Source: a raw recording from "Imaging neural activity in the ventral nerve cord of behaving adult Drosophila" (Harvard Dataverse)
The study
The authors open the dorsal thorax of adult flies, removing flight muscle and part of the gut, so that neurons of the ventral nerve cord and neck connective can be imaged by two-photon microscopy while the tethered fly moves its legs on an air-supported ball.

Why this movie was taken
It is one of many trials made to assess what the DNa01 descending neurons, a pair with axons projecting to leg neuromeres, do during spontaneous behaviour. There is no control group, and the flow sensor shows no air puff. Left: x-z cross-section of the neck connective, 0.104 µm/px horizontally; vertical is depth, scale unknown, and optics elongate spots. Cyan: GCaMP6s (calcium); red: tdTomato (activity-independent); white: both. Cyan rising relative to red reports calcium; shared shifts or changes suggest tissue motion, which is uncorrected. Spots are not individually identified and may include other axons; the fly's left/right is unrecorded. Right: simultaneous infrared side view, with computed yellow marking moving pixels; black where video is missing (it covers 0.7-235.5 s). 325 frames, 0.727 s apart; left images are smoothed means of 2 scans, right images single snapshots, so steps and walking direction are not resolved.

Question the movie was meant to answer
Does calcium in these axons change over the trial, do the spots change together or separately, and how does this relate to the fly's movement?

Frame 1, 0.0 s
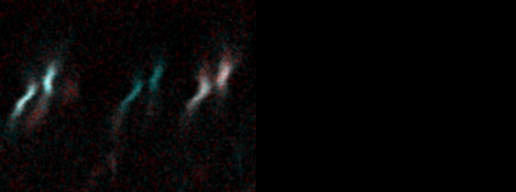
The neck connective carries descending axons from the fly's brain to the ventral nerve cord, and here it is cut in cross-section. DNa01 neurons are a pair whose axons run through it to the leg neuromeres, where descending spikes can influence the circuits that move the legs. Spikes open voltage-gated calcium channels, and the calcium that enters brightens GCaMP6s over a fraction of a second and fades more slowly, while tdTomato reports only how much labelled axon is in the plane. The trial asks whether calcium rises in these axons as the fly moves spontaneously, and whether they act together.

Three groups of labelled processes are visible, more than one DNa01 pair requires, so at least one probably belongs to another neuron; a DNa01 driver line used elsewhere also labels some ascending neurons [PMC12279373]. All groups share one doubled, slanted shape, which probably means the connective shifted between the two averaged scans and need not mean two axons. One flanking group, with a dimmer tdTomato-rich patch beside it, is strong in both markers with GCaMP6s prominent, the middle group shows mostly dim GCaMP6s, and the opposite flanking group has relatively more tdTomato. These differences could reflect resting calcium or simply unequal expression; only later changes within each group can tell. Behaviour is unknown at this moment because the fly video has not begun.

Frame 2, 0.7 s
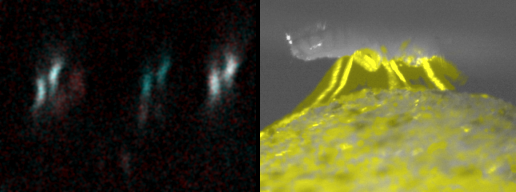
The fly is moving its legs: in the first video frame moving pixels cover the legs and much of the ball's surface, so the legs are probably turning the ball, although one snapshot cannot show stepping or direction. The neck connective moves too. All three axon groups are displaced the same way and their lower parts become steeper together, as expected if body movement carries the nerve cord during scanning. That shared reshaping supports an optical or motion origin for the doubled outline.

Against this common motion, the two flanking groups change differently. The group that had relatively more tdTomato now has more balanced markers, which hints at a calcium rise, while the opposite group dims and loses some of its GCaMP6s dominance. The middle group stays dim and mostly GCaMP6s. Separate calcium changes are possible, but a shifting focal plane could also alter each group, so one interval does not establish an activity event or link it to the leg movement.

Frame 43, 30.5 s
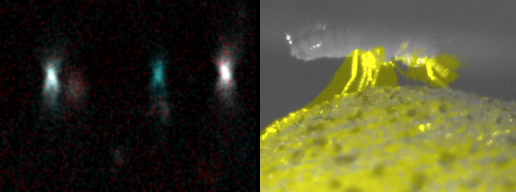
The two flanking axons lose calcium when the fly stands still and regain it, one after the other, when it moves. Legs and ball stop from 3.6 to 6.5 s, and tdTomato comes to dominate both flanks. When the fly sets off at 7.3 s, GCaMP6s rises at once in the axon beside the tdTomato-rich patch and is largely back by 8.7 s, but the opposite axon stays tdTomato-rich until about 10 s and catches up only by 11-12 s. Displacement should affect both markers alike, so these ratio changes probably report spiking that falls on both sides but resumes on one side first. The levels stay unequal later: GCaMP6s is relatively stronger beside the patch at 16.0-18.9 and 20.4 s. One pause cannot show whether activity drives movement or follows it.

The middle process keeps its GCaMP6s signal through the pause, so it probably belongs to another neuron, and the neighbouring patch stays mostly tdTomato.

Each group is single at rest, and during movement all groups split or reshape alike. The doubling is therefore probably the connective shifting between the two averaged scans, rather than paired axons.

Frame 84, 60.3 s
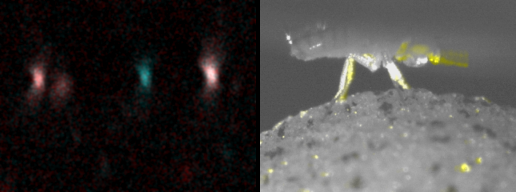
The two flanking axons can change calcium separately, and the changes cluster around stops. Both are GCaMP6s-rich while the fly turns the ball at 30.5-42.9 s. At 43.6-44.3 s the ball slows and stops with only a foreleg moving, and the axon opposite the tdTomato-rich patch loses about half its GCaMP6s by 45.1 s, while the axon beside the patch keeps most of its own. The opposite axon partly recovers as the legs move again by 46.5 s; a longer stop from 47.3 to 50.2 s then empties both. In other work, left-right differences in DNa01 firing accompany turning, and DNa01 is hyperpolarized when a walking fly briefly stops [PMC12279373]. One axon may therefore have stopped firing first around a turn or halt, but direction is unresolved here.

Once the fly moves at 50.9 s, the patch-side axon refills within about 1 s and its partner by 53-54 s. At the next stop the order of loss reverses: the patch-side axon is already falling at 58-59 s, ahead of its partner. By 60.3 s the ball is still and forelegs move off the ball, yet both ratios have fallen. Calcium therefore seems to follow whole-body locomotion more than any leg movement, although residual GCaMP6s makes this tentative.

The middle process stays GCaMP6s-dominated throughout.

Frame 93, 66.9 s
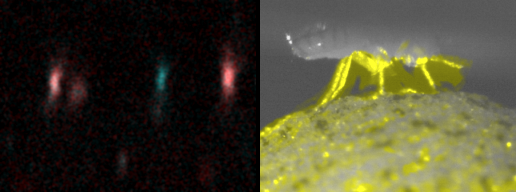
The flanking axons keep losing calcium while only the forelegs move, and begin to regain it when the whole fly moves. From 60.3 to 62.5 s the forelegs move in front of the head, probably rubbing, while the other legs and ball are still; GCaMP6s fades relative to tdTomato on both sides and stays low through the quiet stance at 64.7-65.4 s. This decay over a few seconds fits residual calcium and slow GCaMP6s clearing after firing dropped, strengthening the idea that these axons are tied to locomotion rather than any leg movement.

By 66.9 s the legs and ball are moving and GCaMP6s has partly recovered in both axons, more in the one beside the tdTomato-rich patch. All groups are displaced together, but displacement alone should not raise this ratio. Which came first, movement or calcium, remains unresolved.

The middle process stays GCaMP6s-rich. Faint processes deep to it become clearer from 62.5 s in both markers, so they probably entered the plane.

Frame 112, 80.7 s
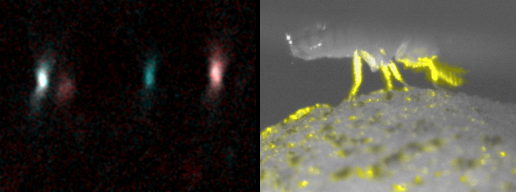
Both flanking axons build up calcium during a locomotor bout, then begin to lose it separately. From 66.9 to 78.5 s the legs step and the ball moves. GCaMP6s gains on tdTomato over several seconds, first in the axon beside the tdTomato-rich patch (69.1 s), then on both sides (71.2-76.3 s). This gradual climb fits calcium from repeated spiking summing in slow GCaMP6s, so its lag behind movement does not show that movement came first.

The opposite axon starts to fade by 78.5 s, with the legs still moving, and is tdTomato-rich at 80.7 s, when the ball is nearly still and the forelegs move ahead of the head, probably rubbing. Its partner remains GCaMP6s-rich. The same axon also faded first near 44 s, but its partner led the fade at 58-60 s, so a standing difference in expression or firing cannot by itself set the order; a turn before the halt could.

The middle process stays GCaMP6s-dominated. All groups split together at 71.2 s, as the connective shifts.

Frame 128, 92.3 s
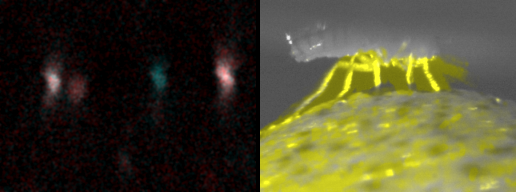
The flanking axons empty of calcium during a long pause in walking and begin to refill once the fly moves its whole body again. From 82.9 to 88.7 s GCaMP6s falls against tdTomato on both sides. The axon beside the tdTomato-rich patch, GCaMP6s-rich at 80.7 s, needs several seconds to catch up with its partner, as expected if its firing stopped later and calcium and the indicator then cleared. The fly stands motionless at 83.6-85.1 s and the forelegs move off the ball at 85.8-88.7 s, yet both ratios stay low. Residual calcium had largely gone by then, so this is stronger evidence that foreleg movement alone does not engage these axons.

The other legs and ball begin to move at 89.4 s, and in that same sample GCaMP6s starts to rise in the axon opposite the patch. The patch-side axon does not rise clearly until 90.9-91.6 s, and by 92.3 s the two have regained similar amounts. This time the opposite axon starts first, the reverse of the refills near 7, 51 and 69 s. The first calcium appears within a sample of the first movement, so their order is unresolved.

The middle process remains GCaMP6s-dominated, and all groups split at 90.1 s as the connective shifts.

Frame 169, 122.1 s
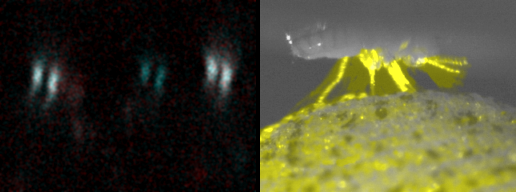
The flanking axons stay loaded with calcium through long, nearly continuous locomotion, and their balance swings from one side to the other. At 93.8-95.2 s, with the whole fly moving, the axon opposite the tdTomato-rich patch is GCaMP6s-rich while the patch-side axon is still reddened by tdTomato; the two match by about 96 s and are both high by 101.1 s. A stop at 101.8-102.5 s takes roughly a third of the signal from each, and both recover by 105-107 s as the legs and ball move again.

The balance then swings twice without a full stop. The opposite axon loses GCaMP6s at 109.0-110.5 s while its partner stays high, and at 114.1-115.6 s the patch-side axon falls to about half its usual walking level while the opposite axon reaches its peak. Both are high by 117.0 s. A fixed difference in expression or firing cannot produce swings in both directions. Independent firing can, and turns to alternate sides would be a natural cause, though direction is unresolved.

At 122.1 s the forelegs reach ahead of the head, but other legs and the ball also move, so high calcium there still fits locomotion. All groups, including the GCaMP6s-dominated middle process, split together as the connective shifts.

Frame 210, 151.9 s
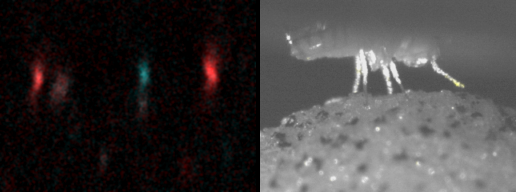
The flanking axons hold high calcium through the rest of a locomotor bout, partly empty at a stop, then swap balance before both empty fully. Legs and ball move until about 136.6 s; the axon opposite the tdTomato-rich patch is the less GCaMP6s-rich of the two at 132.3 s and has recovered by 136.6 s. From 137.4 to 139.6 s the fly stops and both axons lose about half their GCaMP6s together.

When the legs move again at 140.3 s, the opposite axon jumps back by 141.0 s while the patch-side axon stays tdTomato-rich. By 143.2 s the pattern has reversed, the patch-side axon being GCaMP6s-rich and its partner falling. A swap in about 2 s, while the fly keeps moving, means the two axons fire independently, perhaps with turns to alternate sides, though direction is unresolved.

The ball slows from 144.7 s and is still by 146.1 s. A foreleg goes on moving ahead of the head, yet tdTomato dominates both flanks by 146.8 s and further at 151.9 s, with the fly almost motionless. This again ties the axons to whole-body locomotion. Both signals halve in a little under 2 s, as cleared calcium and slow GCaMP6s would allow.

The middle process stays GCaMP6s-dominated throughout, so the loss is not a general failure of GCaMP6s signal.

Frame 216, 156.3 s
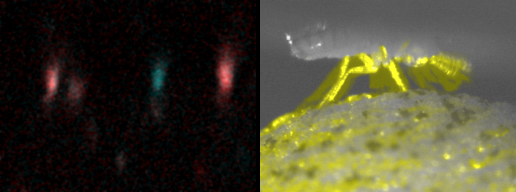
Both flanking axons begin to refill with calcium as soon as the fly starts moving its whole body. Through 154.1 s the fly stands with only a foreleg moving ahead of the head, and tdTomato dominates both flanks at the lowest GCaMP6s ratios yet seen. At 154.8 s the forelegs swing and the other legs and ball begin to move. By 155.5 s, with everything moving strongly, GCaMP6s has risen slightly on both sides, and by 156.3 s it has more than doubled from its resting level in both axons, though they still look tdTomato-rich.

Starting from nearly empty axons, this is a clear onset: the first detectable calcium comes within about one sample (0.7 s) of the first movement, and the pair rises together. A lag this short is within what GCaMP6s rise time, scan averaging and video timing allow, so it does not show whether firing or movement came first.

All groups shift sideways together as the connective moves, but the middle process stays GCaMP6s-dominated, so displacement alone is an unlikely cause of the flanks' ratio change.

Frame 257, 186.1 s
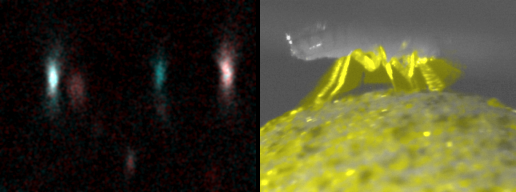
The flanking axons refill piecemeal during stop-and-go movement, empty at a longer stop, then refill one after the other and diverge. The axon beside the tdTomato-rich patch is ahead at 158.5 s, just before a brief halt at 159.2 s. GCaMP6s is intermediate on both sides at 161.4 s, with legs and ball moving, and at 162.8 s the patch-side axon is nearly full while its partner lags. The fly stands at 164.3-166.4 s and tdTomato dominates both flanks again.

After movement resumes at 167.2 s the opposite axon rises first, but by 169.4-170.1 s the patch-side axon has overtaken it. Both are GCaMP6s-rich by 172-173 s, as summed calcium from sustained spiking would produce, and remain so in most samples to 181.0 s, with a dip around a short halt at 177.4 s. When the fly slows at 182.5 s both lose calcium; by 186.1 s, with strong movement, the patch-side axon has regained it and its partner has not. Locomotion therefore does not fix both levels equally; firing probably recovered on one side only, perhaps during an unresolved turn.

The middle process stays GCaMP6s-dominated and the patch mostly tdTomato, and a shared shift of the connective would not favour one axon's GCaMP6s.

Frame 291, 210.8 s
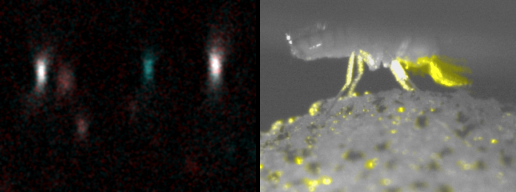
The flanking axons go through another full cycle, emptying of calcium during a stop and refilling as the fly resumes locomotion. At 190.4 s the ball is nearly still and only a foreleg moves much; the axon beside the tdTomato-rich patch has lost some GCaMP6s but still has more than its partner. After a short burst of movement the fly stands motionless from 192.7 to 200.7 s. The two axons now empty almost in step, each signal halving in about 1.7 s, as expected when firing stops and calcium and the indicator clear.

The legs begin to move again at 201.4 s, and by 202.1 s the axon opposite the patch has more than doubled its GCaMP6s while its partner has barely risen; both still look tdTomato-rich at 202.8 s. By 204.3 s the order has flipped: the patch-side axon overtakes, and the opposite axon does not fill until 209.4 s. One side therefore starts the bout and the other then dominates it, as two separately driven axons could do in successive turns. Detectable calcium again appears within about a sample of movement.

At 210.8 s the forelegs move ahead of the head, probably rubbing, over a nearly still ball, and both axons show balanced markers, probably calcium left from the bout.

The middle process stays GCaMP6s-dominated, even as the connective shifts sideways.

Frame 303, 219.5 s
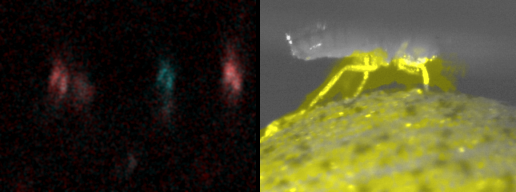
The flanking axons empty of calcium while only the forelegs work, then start to refill one side at a time when the fly begins to move its whole body. From 210.8 to 215.1 s the forelegs keep moving ahead of the head, probably rubbing, over a still ball. GCaMP6s falls against tdTomato on both sides, clearly by 212.2 s and further to 215.1 s. This nearly matched decay, with each signal halving in about 1.5 s, supports the reading that the balanced markers at 210.8 s were residual calcium from the previous bout, clearing after firing fell.

At 216.6-218.1 s the other legs and ball move in short, weak bursts. The axon opposite the tdTomato-rich patch nearly doubles its GCaMP6s by 217.4 s, while the patch-side axon stays at its floor until 218.8 s. Only by 219.5 s, with strong leg and ball movement, has the patch-side axon also begun to rise, and both still look tdTomato-rich. These hesitant first movements therefore engage one axon about 2 s before the other, perhaps as the legs adjust or the fly starts a turn; direction is unresolved.

The middle process stays GCaMP6s-dominated, although it and the flanks broaden or split as the connective shifts.

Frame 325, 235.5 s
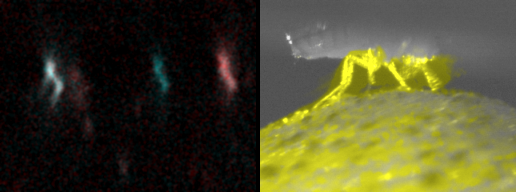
The flanking axons load with calcium as locomotion continues, lose some at two stops, then refill mainly on one side. From 219.5 s the axon beside the tdTomato-rich patch climbs to its full walking level by 221.7 s, overtaking its partner, which had started first and is only about half loaded. The partner catches up at 223.2-224.6 s, so one axon leads the start and the other the main rise.

The fly halts briefly at 225.4 s, and GCaMP6s dips, mostly in the opposite axon, which recovers by 228.3 s as the legs move. A second stop at 229.0-230.4 s, with a foreleg moving ahead of the head, lowers both. Once the whole fly moves again, the patch-side axon regains GCaMP6s from 232.6 s and is rich in it at 235.5 s, while its partner stays tdTomato-rich. One side probably fires more, perhaps in a turn, though direction is unresolved.

All groups bend together at 235.5 s, but this shared shift would not favour one axon's GCaMP6s. The middle process stays GCaMP6s-dominated.

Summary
Descending axons carry brain signals through the neck connective to the leg circuits. Spikes admit calcium, which brightens GCaMP6s against tdTomato and clears slowly. The two flanking axons, presumably the DNa01 pair, repeatedly loaded with calcium during whole-body movement and emptied during pauses. Their GCaMP6s/tdTomato ratio ranged about sixfold. They refilled from 66.9 to 76.3 s, held high calcium through most of the movement from 96 to 137 s, and were high again at 172-181 s. tdTomato dominated at 5.8, 50.2, 64.7, 86.5-88.7, 146.8-154.1 and 194.1-200.7 s, when the fly stood or moved mainly its forelegs. After stops the signal halved in roughly 1.4-2.4 s, as slow GCaMP6s would allow.

The pair also separated around starts, stops and during movement, in both directions: the axon beside the tdTomato-rich patch was higher near 9, 45, 109, 143, 204 and 235 s, its partner near 94, 115, 141, 167 and 202 s. The middle process kept the same GCaMP6s moving or still and probably belongs to another neuron. The connective shifted during movement, displacing all processes together, so displacement alone poorly explains ratio changes confined to one or both flanks.

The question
The movie answers partly. Calcium very probably changes in the flanking axons: both are tdTomato-dominated at 64.7 s, in a still fly, and GCaMP6s-rich at 122.1 s, with legs and ball moving. They mostly rise and fall together, but brief one-sided differences are common during movement. The middle process does not follow them. Calcium is associated with whole-body movement, yet movement does not keep both axons full. Calcium follows ball movement best with a delay of about 0.7-1.5 s, although its first rise often falls within a sample of the first movement (89.4, 155.5, 202.1 s); indicator kinetics and scan averaging hide the true order. Cause, turning and axon identity remain unresolved in this one trial without controls.

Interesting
1. Foreleg movement without locomotion does not sustain calcium (60.3-63.2, 85.8-88.7, 146.1-150.5, 210.8-215.1 s): late in pauses it is as low with forelegs moving as in a motionless fly. DNa01 may be recruited for locomotion but not foreleg grooming, and elsewhere it is hyperpolarized when a walking fly briefly stops [PMC12279373]. Moderately sure; grooming itself is inferred. Test with high-speed behaviour scoring, several flies, and silencing or activation during both behaviours.

2. The two axons take turns. In later restarts (141, 167, 202 and 217 s) the axon opposite the patch rises first and the patch-side axon overtakes within about 2-3 s; in early ones (7 and 51 s) the patch-side axon leads. A standing offset of about 20% in ratio fits unequal expression, but these reversals need independent firing. Right-left differences in DNa01 firing relate to turning elsewhere [PMC12279373], so successive turns are a good guess. Asymmetry is sure; its cause is not. Test by recording ball rotation with both axons' motion-corrected ratios.

3. The middle process keeps its GCaMP6s in rest and movement, and a similar one appears in another fly of this line. It could be tonically active, or merely express little tdTomato. One DNa01 driver line also labels ascending neurons [PMC12279373], so it may not descend at all. I am fairly sure it is functionally distinct, but not that it is active. Test by tracing it, measuring expression and recording its spikes.

